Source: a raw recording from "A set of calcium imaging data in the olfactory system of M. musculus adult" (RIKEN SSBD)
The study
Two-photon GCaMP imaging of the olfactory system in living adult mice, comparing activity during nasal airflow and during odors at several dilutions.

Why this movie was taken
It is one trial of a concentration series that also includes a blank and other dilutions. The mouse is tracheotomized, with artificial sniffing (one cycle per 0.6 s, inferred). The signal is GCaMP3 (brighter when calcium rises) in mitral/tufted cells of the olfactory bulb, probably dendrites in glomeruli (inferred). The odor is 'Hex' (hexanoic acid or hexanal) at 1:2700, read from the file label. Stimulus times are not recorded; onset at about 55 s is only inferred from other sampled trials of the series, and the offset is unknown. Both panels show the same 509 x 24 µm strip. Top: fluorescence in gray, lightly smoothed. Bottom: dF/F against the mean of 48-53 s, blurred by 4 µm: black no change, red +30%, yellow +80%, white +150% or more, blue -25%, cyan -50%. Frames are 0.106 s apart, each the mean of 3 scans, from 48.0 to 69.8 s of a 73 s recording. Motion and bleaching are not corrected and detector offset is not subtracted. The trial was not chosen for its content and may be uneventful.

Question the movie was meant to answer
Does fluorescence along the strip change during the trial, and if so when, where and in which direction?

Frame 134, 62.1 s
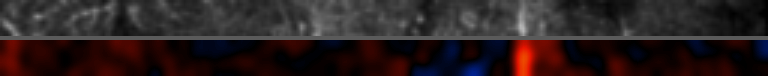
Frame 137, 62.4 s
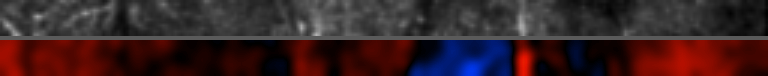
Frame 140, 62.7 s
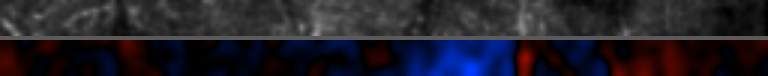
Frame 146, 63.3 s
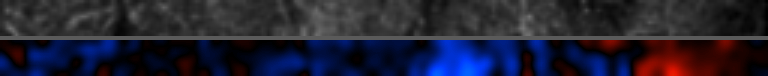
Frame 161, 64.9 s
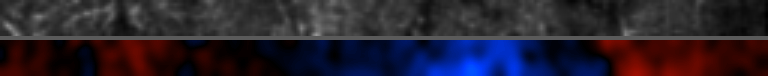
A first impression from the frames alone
Same-site suppression outlasts the odor response, and the sniff rhythm is lost. Seen: after about 6 s of strong excitation the same mitral/tufted neuropil falls below its pre-odor level by 62.4 s. It stays about 15-18% low to 69.8 s with a sharp edge at the gap. Measured in the notes: its sniff swing drops from about 4% to 0.5% while the thin processes keep cycling, and the deficit recurs at 1:8100 and 1:900 but not in the blank. Inference: the glomerulus has temporarily lost its airflow drive as well as its odor drive. If odor and airflow responses share the same sensory neurons, adaptation to odor would silence both. Presynaptic inhibition of the axons, feedback inhibition or a slow potassium current could do similar things. Bleaching does not explain a spatially sharp loss of rhythm.

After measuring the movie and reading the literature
Smell-activated brain patch goes quiet after odor ends
In one mouse's smell center, a patch of nerve-cell branches that an odor had strongly excited fell below its resting brightness and almost stopped pulsing with each sniff in 3 of 4 odor trials, while patches that had responded weakly kept pulsing; after the strongest odor it kept pulsing, but at a different moment in the sniff.

What is missing comes first. The cause needs sensory-terminal imaging, an airflow-only series after odor, and inhibitor tests; none can be run on these files. The 1:100 trial counts against a simple loss of drive.

Olfactory bulb glomeruli collect input from sensory neurons sharing one receptor, and mitral/tufted dendrites in them pulse with each sniff even without odor. The reader claimed that one strongly driven glomerulus afterwards sinks and stops pulsing.

It does, in 3 of 4 odor trials. Here a domain about 60 µm wide (G4) rises 161% during odor, crosses baseline near 62.1 s and stays about 32% low (20-27% under other black levels). Its 1.67 Hz swing falls from 8.7% to 0.6%, with no overlap of cycle sizes. G1, G2 and G6 keep pulsing, so air still moved. Lateral shifts are at most a quarter pixel and nothing is clipped. The same happens at 1:8100 and 1:900. In the single blank the rhythm largely survives, though its mean drifts to -9% late.

At 1:100 G4 keeps pulsing and stays bright until about 68 s. But its rhythm has shifted by 122°, toward the odor phase, and wanes; lingering odor is the simplest reading. The tiny residues at lower doses are shifted similarly, 120-139°. So in 4 of 4 odor trials, and not in the blank, the rhythm at the original phase is gone or reversed. The adjoining process and G5 point the same way, with weaker statistics. The large fall in mean is confined to G4.

The interpretation is only partly supported. Reduced sensory input leads narrowly (about 45%), helped by published peripheral habituation (PMC4585128) and glutamate-matched suppression (PMC8059884). Intrinsic after-hyperpolarization or feedback inhibition is close behind, and PMC13066794 argues that adaptation alone is not enough. The pre-odor rhythm of G4 is nearly opposite to G1-G3, so it may be sniff-timed inhibition of tonic firing. Losing tonic activity would then remove it without any loss of mechanosensory drive.

Averaging and smoothing are the same before and after odor and cannot produce a local loss. They could add neighbor signal to the residue.

Inverted, lasting OFF states in mouse glomerular dendrites are known (PMC13066794, opened). What remains new is the sniff-phase readout in that state, from one glomerulus in one mouse. The likely source paper, Iwata and colleagues 2017, could not be read and may already show it.

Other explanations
1. Intrinsic after-hyperpolarization or same-glomerulus feedback/presynaptic inhibition, about 30%. FOR: tonic and rhythmic signals go together; G4 and G5 differ in mean. AGAINST: residual drive still gets through at 1:100. Needs blockers or presynaptic imaging; cannot be run here.

2. Lateral inhibition or network rebound, about 15%. FOR: G6 shows an off response at all doses (+32, +44, +22, +14% at 63-65.5 s in 1:2700, 1:8100, 1:900, 1:100). AGAINST: G6 decays while G4 stays flat. G5 being spared in the mean is weak evidence against it, because G5 also loses its pre-odor phase.

3. The pre-odor rhythm was not direct airflow excitation. In G4 it is nearly opposite in phase to G1-G3 (194-219° against 0, about 340, about 30-48°), so it may be sniff-timed inhibition of tonic firing or trace odor. Not excluded; it weakens the words 'airflow drive' under any cause.

4. Motion/focus, under 3%: small shifts, stable neighbors. No z-stack, so axial drift is excluded only indirectly.

5. Bleaching or indicator damage, under 3%: G5 and the process reach the same dF/F but fall little; pre-odor rhythm is back in every trial.

6. Hemodynamic absorption, contribution only: could add a few percent but not remove the rhythm (inference).

7. Airflow stopping: excluded by G1, G2, G6 cycling.

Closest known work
Nearest, PMC13066794 (opened by passages): mouse M/T glomerular dendrites show OFF states anticorrelated with ON after 5 s odors, lasting seconds; it says sensory adaptation alone cannot explain ON excitation turning to OFF activation or inhibition, which counts against my leading cause. Same: excited domain falls, another (G6) rebounds. Left as new here: the sniff-cycle amplitude and phase during that state, not seen in the passages read.

PMC4585128 (opened): 30 s odor reduces later glomerular odor responses for minutes, attributed to sensory neurons. Different: longer exposure, no baseline or airflow rhythm.

PMC13116878 (opened): basal glomerular activity depends partly on airflow-evoked sensory firing; summarizes Iwata 2017 as airflow responses in about 50% of sensory-axon glomeruli and 80% of mitral ones. Different: nostril plug and ablation.

PMC8059884 (opened): suppressive M/T calcium responses nearly always accompany suppressed glutamate. Different: scored only to 0.5 s after offset.

PMC7378796 (opened): sniff-locking of OSNs and M/T cells; no post-odor loss in passages read.

Not opened: Patterson 2013 PNAS (odor afterimage, cited by PMC13066794), PMC8369031 (adaptation review).

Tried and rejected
Went against the reading: 1:100 lacks the deficit; blank mean drifts to -9% and short-window rhythm falls late; the post/pre rhythm ratio in G4 across doses is not monotonic (0.11, 0.08, 0.16, 1.37 from 1:8100 to 1:100); G5 keeps 0.37-0.80 of its rhythm amplitude at the three lower doses, at a shifted phase; the process residue at 1:8100 and 1:2700 is too small to give a phase.

G3, weakly excited, also loses some rhythm (post/pre 0.72, 0.68, 0.65, 0.52 from 1:8100 to 1:100; blank 1.08), but concentration is confounded with file order, so no dose claim is made.

PROCESSING: 3-scan averaging and smoothing act equally before and after, so cannot create the loss; smoothing could leak neighbor rhythm into the small residue; black level and gamma change the size of the mean fall, not its sign. The excerpt ends at 69.8 s, so duration is a lower bound. Rejected: duplicates, clipping, lateral motion, airflow stop.

Corrected from my first draft: G4 is about 60 µm wide, not 20, and G5 is spared only in the mean.

